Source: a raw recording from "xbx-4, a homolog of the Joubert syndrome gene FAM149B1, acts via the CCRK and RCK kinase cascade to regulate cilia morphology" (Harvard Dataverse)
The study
The authors examine XBX-4, the worm homolog of the Joubert syndrome protein FAM149B1, in sensory cilia of live C. elegans, in wild type and in mutants of dyf-18, which encodes the worm CCRK kinase. The deposit holds GFP time-lapses of AWA, amphid and phasmid cilia, with kymographs and particle velocities.

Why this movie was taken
It is one of several wild-type AWA recordings, collected to make kymographs and compare with dyf-18 mutants. All recordings were deposited, including those filed as not moving or discarded, so movement should not be assumed. The head is imaged at the cilia of the AWA olfactory neuron. Grey is XBX-4::GFP, expressed from a gpa-4-derived AWA promoter (promoter and tag order inferred from the file name); dendrites and tissue autofluorescence may also appear. Single plane, one channel, 218 frames about 0.301 s apart (0 to 65.3 s), 0.133 µm per pixel, field about 68 µm wide. No stimulus is recorded; age, immobilisation and orientation are unknown. Frames are lightly smoothed, with fixed contrast, gamma 0.68 and no bleach correction; bright spots may clip. The stack was probably motion-aligned, so shifting black edges and whole-image jumps or rotations can be artefacts.

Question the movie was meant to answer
Where is XBX-4::GFP in wild-type AWA cilia, and do any fluorescent particles move along them, in which direction and how fast?

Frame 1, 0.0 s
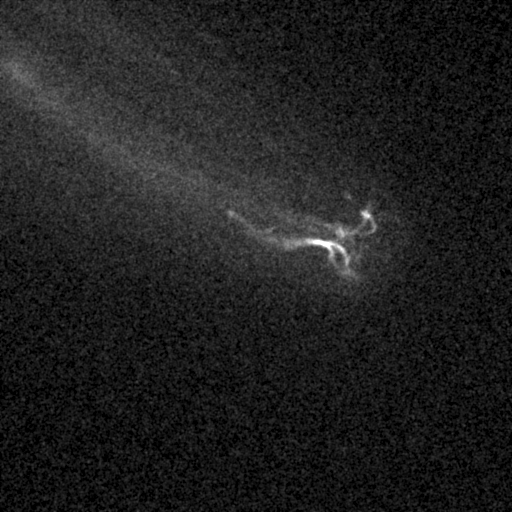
AWA is a paired olfactory neuron that detects volatile attractants such as diacetyl. Each AWA sends a dendrite to the nose, where its cilium branches inside a pocket of the amphid sheath glia, spreading receptor-bearing membrane. By electron microscopy one short unbranched stalk divides into as many as 80 branches that reach into the neighbouring dorsal and ventral lips [PMC3965213]. In C. elegans cilia generally, kinesin-2 motors carry intraflagellar transport trains from base to tip and dynein returns them. Kinases of the CCRK family, including DYF-18, help regulate ciliary transport and length. The experiment asks whether XBX-4 also travels along the axoneme or stays in place, with this animal as part of the wild-type reference for dyf-18 mutants.

Here XBX-4::GFP is concentrated in the branched endings near the nose. It is strongest in a trunk of about 3 µm just before a fork, a length close to the roughly 2.5 µm AWA stalk [PMC11593760], and continues into two curved branches that converge or overlap in projection. A thinner, fainter process runs back about 13 µm from the fork to a small spot, too far for a stalk that short, so it is more likely distal dendrite or a neighbouring process than the ciliary base. The diffuse band behind is probably out-of-focus dendrite or autofluorescence. A second, dimmer arbor ends in a bright focus on a hook. It lies only 2 to 3 µm from the fork and is sharp in the same plane, which fits branches of the same cilium fanning toward another lip at least as well as the partner AWA. One frame cannot separate moving particles from fixed ones.

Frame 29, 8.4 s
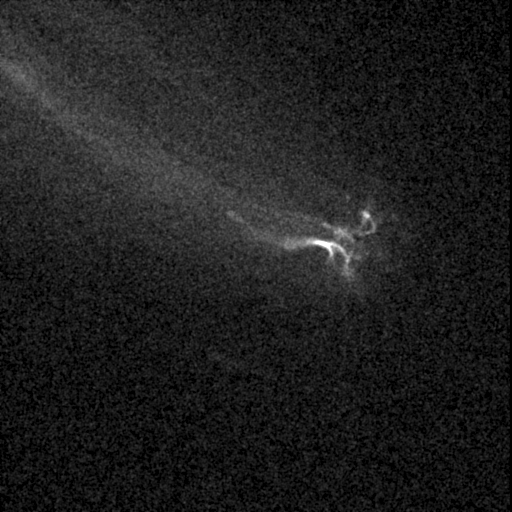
XBX-4::GFP keeps the same overall pattern for these 8 s: the AWA trunk before the fork stays the brightest segment and the two branches beyond it keep their course. This persistence suggests a stable or continually replenished pool in the ciliary stalk, rather than one passing cluster, though a favourable focal plane would also help it stand out.

The fine branches flicker from view to view, but most of this is detection noise. The inner branch looks like a short stub at 8.4 s, yet it still curves faintly to meet the outer branch when neighbouring moments are taken together, so the loop has not opened. The compact spot on the outer branch at 2.7 s does not persist. The spot beside that branch at 5.7 s is different: it stays at one place, so it is probably a fixed accumulation or a branch seen end-on. Two slower changes are steadier. The spot at the end of the thin rear process loses about a quarter of its signal, while the dimmer arbor's root strand strengthens, as expected if the head is tilting slightly through the focal plane. IFT trains, typically moving around 1 µm/s in worm cilia, would travel more than a micrometre between these views, and none can be followed here.

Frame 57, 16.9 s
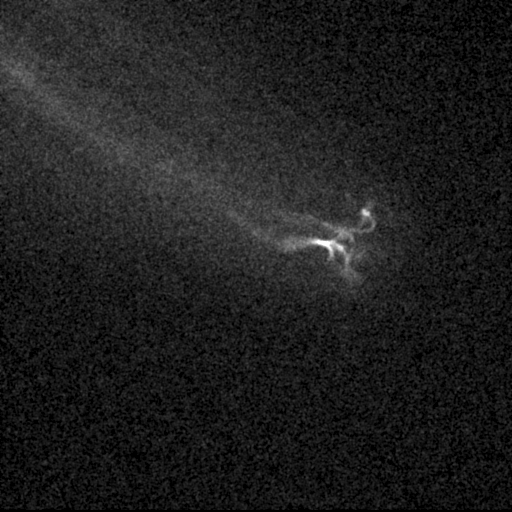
The dimmer AWA arbor begins to shift relative to the brighter one: from about 10 s its terminal hook and bright focus slide back toward the body, by roughly 0.2 µm at 16.9 s, while the fork and its two branches hold still. At the same time the trunk dims at its rear end to about two thirds of its starting level, though it stays brightest next to the fork, and the spot at the end of the thin rear process continues a steady fade to about 40% of its first value. A slow tilt or bending of the nose explains these linked changes better than transport, because whole structures shift or fade together over seconds. Bleaching probably adds to the fading.

The inner branch seems to lengthen at 9.9 and 12.6 s and to shorten by 16.9 s, but it remains a faint closed loop over any couple of seconds, so there is no sign of axoneme growth or loss. A faint bridge starts to show between the fork and the dimmer arbor, which bears on whether the two belong to one cilium. XBX-4 in the terminal focus moves with its hook rather than along it, so it behaves as a persistent accumulation or a branch seen end-on, not a travelling train. No directed particle movement can be followed here.

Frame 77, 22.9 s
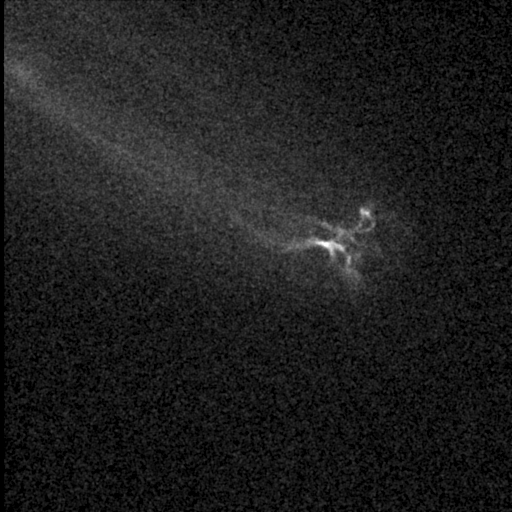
AWA keeps its XBX-4::GFP in the same trunk and branches through 22.9 s, but the geometry around it is still changing. The dimmer arbor's hook goes on sliding toward the body and is now roughly 0.4 to 0.5 µm from where it began, while the fork stays in place. The bright part of the trunk draws in toward the fork, from about 2.3 to 1.8 µm, and the spot at the end of the rear process is almost gone. These changes run steadily in one direction, so a continuing tilt or bending of the nose, with some bleaching, is likelier than XBX-4 leaving the stalk in trains.

A bridge between the fork and the dimmer arbor is now distinct. It could be a real branch coming into the plane or two processes crossing in projection, but it makes one shared cilium more plausible. The outer branch looks interrupted just past the fork at 22.9 s, with a short bright piece beyond. Taken over two seconds it is continuous, only dim at that bend, so this is no sign of a departing cluster. The bright trunk has now lasted far longer than a typical IFT train would take to cross it, so a retained or steadily replenished pool fits best. Behind the cilia, the diffuse band shows no discrete particle, so dendritic delivery is not visible here either.

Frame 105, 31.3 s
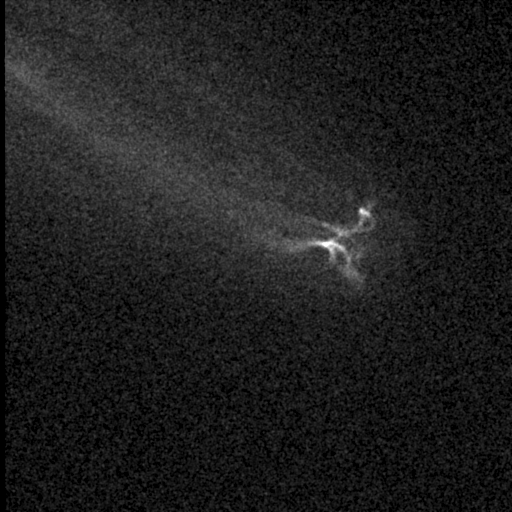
AWA comes to rest in its new posture: the dimmer arbor's hook completes its slide by about 27 s, some 0.6 µm closer to the body than at the start, and then holds still. The bridge to the fork is at its clearest around 27 s and remains at 31.3 s. A connection that sharpens as the two arbors move relative to each other could be a branch brought into the plane or a new overlap in projection, so whether they form one cilium is still open.

XBX-4::GFP remains strongest at the trunk and fork, with the bright stretch steady at about 1.8 µm, supporting a retained or constantly replenished pool. The trunk, fork and branches dim together around 28 to 30 s and recover by 31.3 s. A change so nearly simultaneous along the whole arbor points to focus, since trains would spread along it at about 1 µm/s. The outer branch is continuous and the inner branch still closes faintly onto it; their apparent gaps and stubs last single frames and reflect noise. The thin rear process stays barely traceable. No directed transport can be followed by eye.

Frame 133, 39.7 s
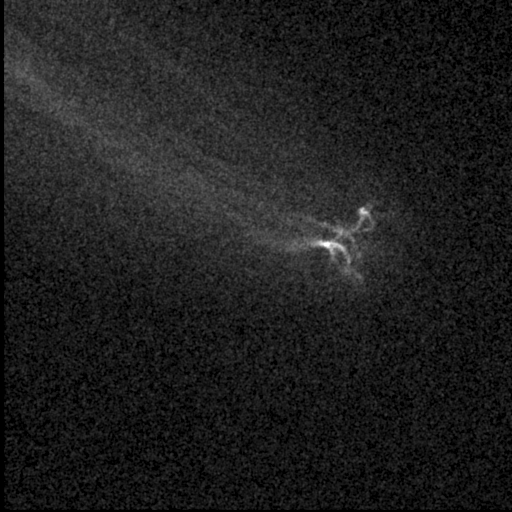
AWA still keeps most of its XBX-4::GFP in the trunk and fork, now for almost 40 s, so a retained or steadily replenished pool remains the best reading. The arbors hold the posture reached by 27 s: the terminal focus, its hook and the bridge to the fork no longer move relative to the bright branches.

A fine strand becomes easier to see. It leaves the dimmer arbor's hub and curves down to join the outer branch partway along, patchy at 34.0 s and more continuous by 37.0 to 39.7 s. Its patches recur without advancing, so they mark a thin branch near the detection limit rather than moving trains. This suggests that XBX-4 also enters fine side branches, at lower apparent levels than the trunk, and it gives a second possible contact between the two arbors besides the bridge. The small spot just outside the outer branch is a separate feature, more than a micrometre beyond that branch and still in the place it held at 5.7 s.

The outer branch looks weaker beyond its middle and the inner stub fainter at 39.7 s, but both remain traceable over a couple of seconds. No directed movement can be followed.

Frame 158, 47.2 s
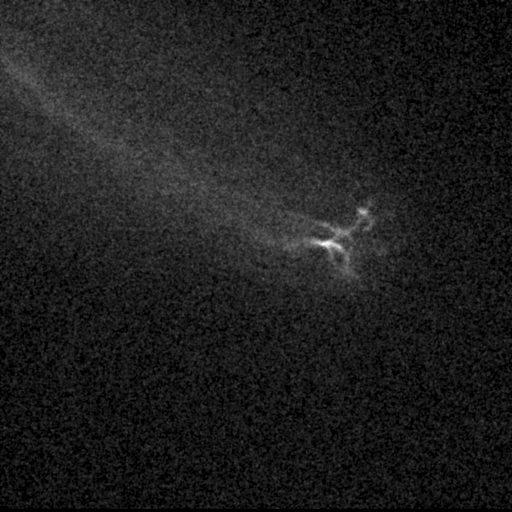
AWA still holds most of its XBX-4::GFP in the trunk and fork at 47.2 s, which again favours a retained or steadily replenished pool. The bright stretch continues to draw in toward the fork, to about 1.5 µm, and the trunk is now near its dimmest, with signal down in most branches as well. A decline shared by so many parts fits bleaching plus slight defocus better than a train leaving in either direction, and no spot is seen to leave.

The inner branch is traceable almost to the outer one, and the fine strand remains weakly present although it is hard to see at 47.2 s itself. The dimmer arbor's root strand holds its brightness and can be followed farther back, while its terminal focus weakens in place. The hook looks broken in single views but is still whole over two seconds, so XBX-4 has not left that branch. Behind the cilia, the diffuse band carries no trackable particle. Directed transport remains unresolved by eye.

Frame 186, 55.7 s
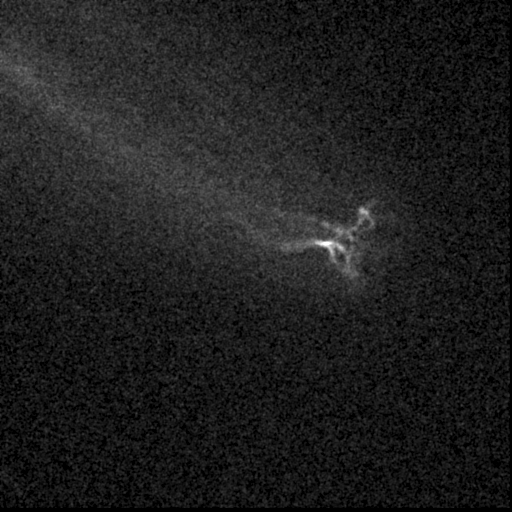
AWA's trunk brightens abruptly between about 52 and 53 s: the part just behind the fork gains roughly a third within a second and stays brighter to 55.7 s, so its bright stretch again reaches about 1.7 µm back. The fork and inner branch rise with it. An increase that appears along several micrometres at once is much too fast for trains moving at about 1 µm/s, so the arbor has probably moved back toward focus, and this is not new XBX-4 entering. The process directly behind the trunk can be followed for about 5 µm again, but the far rear spot does not return.

The fine strand is at its clearest around 48.7 s, running from the dimmer arbor's hub to the outer branch and meeting it in a Y. The outer part of the "outer branch" may therefore be shared with, or overlapped by, this strand. A small side projection at 51.5 s is not traceable afterwards, and in one frame it cannot be told from noise. At 55.7 s the inner branch closes onto the outer one and the hook is whole, as both have been over every longer view. XBX-4 therefore occupies these branches persistently. No directed transport can be followed.

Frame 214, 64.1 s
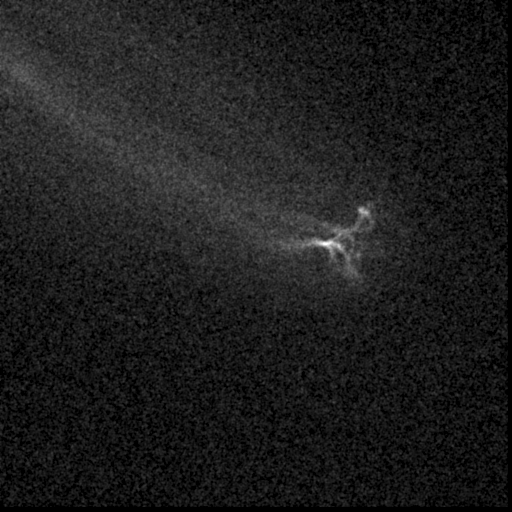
AWA still keeps XBX-4::GFP concentrated in its trunk and fork at 64.1 s, so this pool has outlasted any single IFT train by far. Retained protein fits best, but steady exchange, or trains too faint or closely spaced to resolve, would look similar. The trunk loses part of its recent gain by about 60 s, again along its whole length at once, as a focus change would produce.

The inner branch looks like a stub at 59.9 s, but it still closes faintly onto the outer branch over a couple of seconds, so no branch is being lost. The dimmer arbor's terminal focus and hook remain in place, and its fine strand, reduced to patches in single views, keeps its average signal.

The bridge between the arbors is weaker from about 57 to 62 s and clear again at 64.1 s, where it seems to meet the fork. The bridge, the strand and the sharing of one focal plane over such a short distance favour one branched cilium. The dimmer arbor's separate root strand keeps an overlapping partner process possible. XBX-4 thus occupies trunk and branches.

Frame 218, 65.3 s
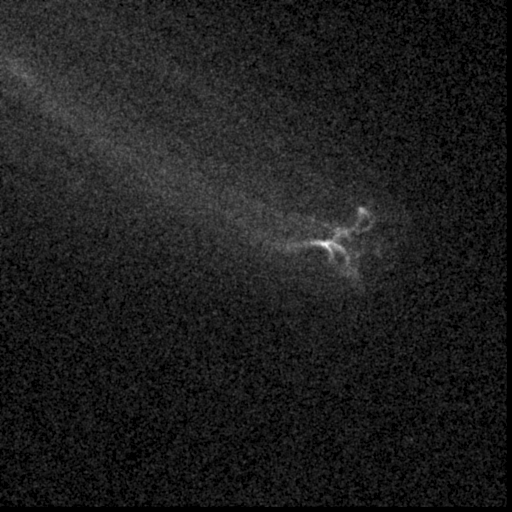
AWA ends the recording with XBX-4::GFP still strongest in the trunk and fork, after 65 s. Over this last second the views are 0.3 s apart, so a typical IFT train would shift only about 0.3 µm per step and an isolated bright one should be followable. None is, in either direction.

The fine strand beside the outer branch seems to sharpen into a line about 2 to 3 µm long at 64.4 s and then break up. Filling that length in 0.3 s would need nearly 10 µm/s, far above usual IFT speeds, and the strand is steadily present over the last few seconds, so the flicker is noise. The outer branch, the faint inner loop, the hook with its terminal focus and the bridge between arbors all persist.

Taken over the whole recording, no single track stands out, but fluctuations in the stalk, within about 3.5 µm behind the fork, show a weak bias: they tend to move toward the tip at about 0.6 to 0.7 µm/s (plausible range 0.5 to 1.0). The rear process, the outer branch and the dimmer root show no such bias. A stalk-only signal would match AWA, where the IFT protein OSM-6 is seen moving in the stalk and very rarely in thin branches [PMC11593760]. Trains would then be faint, probably carrying only a few percent of the local XBX-4::GFP over a large standing pool. This is suggestive, not proof.

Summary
AWA detects volatile attractants through a cilium whose short stalk divides into a branched tree at the nose. In worm cilia generally, kinesin-2 and dynein carry IFT trains in opposite directions, and CCRK-family kinases such as DYF-18 help regulate this transport and cilium length. Here XBX-4::GFP marks a trunk, its fork and finer branches from 0 to 65.3 s. The trunk just before the fork, probably the ciliary stalk, stays brightest throughout, consistent with a retained or continually replenished pool.

The finer parts persist too. The inner branch loop, outer branch, hook and fine strand flicker in single frames because of noise, but all remain over any couple of seconds. The real changes are slower. From about 10 to 27 s the dimmer arbor's hook slides some 0.6 µm toward the body while the fork holds still, and a bridge between the two arbors becomes visible. The bright stretch of trunk shrinks from about 3 to 1.8 µm by 22.9 s, and the spot about 13 µm behind the fork fades steadily and does not return. Near 52 to 53 s the trunk, fork and inner branch brighten together. Tilt or bending of the nose, focus changes and some bleaching fit these better than ciliary remodelling.

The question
The movie answers location well: XBX-4::GFP occupies the AWA ciliary stalk and branches, strongest just before the fork at all times. The thin rear process and its spot lie too far back for a stalk of about 2.5 µm [PMC11593760], so they are more likely dendrite or a neighbouring process than the ciliary base, but no marker identifies them.

It answers movement only weakly. No individual particle can be followed in either direction, including in kymographs of all frames. Fluctuations in the stalk do show a small statistical bias toward the tip, at about 0.6 to 0.7 µm/s (plausible range 0.5 to 1.0), which is absent from the rear process, the outer branch, the dimmer root and the tissue beside the stalk. Recurring trains carrying 10% or more of the local signal should have been detectable, so any XBX-4 trains here are fainter or rarer. The brightest trunk is clipped in the first 20 s or so, but the bias is also found afterwards. Two of three other wild-type recordings examined lean the same way, and one dyf-18 recording shows plain one-way tracks along a process, so movement can be seen in such data when it is strong. No retrograde bias appears here.

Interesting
1. XBX-4::GFP is persistently enriched in the trunk before the fork. The enrichment could mark a retention site, bundled branches or dense IFT traffic. I am confident that it persists, but not of its cause. Photobleaching the stalk would measure exchange, and z-stacks with a membrane or tubulin marker would test whether XBX-4 exceeds local ciliary volume.

2. The stalk shows a weak tipward bias that the outer branch lacks. XBX-4 may ride a few IFT trains over a large standing pool; the IFT protein OSM-6 likewise moves in the AWA stalk and very rarely in thin branches [PMC11593760]. Confidence is low to moderate. Faster imaging after bleaching the stalk, with an IFT marker alongside, would reveal single trains.

3. The dimmer arbor may belong to the same cilium. It lies 2 to 3 µm from the fork in the same plane, is joined by a bridge and a fine strand, and AWA branches do spread to both dorsal and ventral lips [PMC3965213]. Where both AWA cilia are in view in another wild-type recording, their stalks lie about 15 µm apart. Its separate root strand keeps an overlapping partner process possible. Confidence is moderate. Z-stacks, or labelling only one AWA, would decide.

4. The dimmer arbor's hook carries a bright focus that moves with the branch and persists, dimmer, to the end. XBX-4 could accumulate near a tip, or the branch could be seen end-on. Confidence in tip enrichment is low. A membrane marker in three dimensions would separate these.

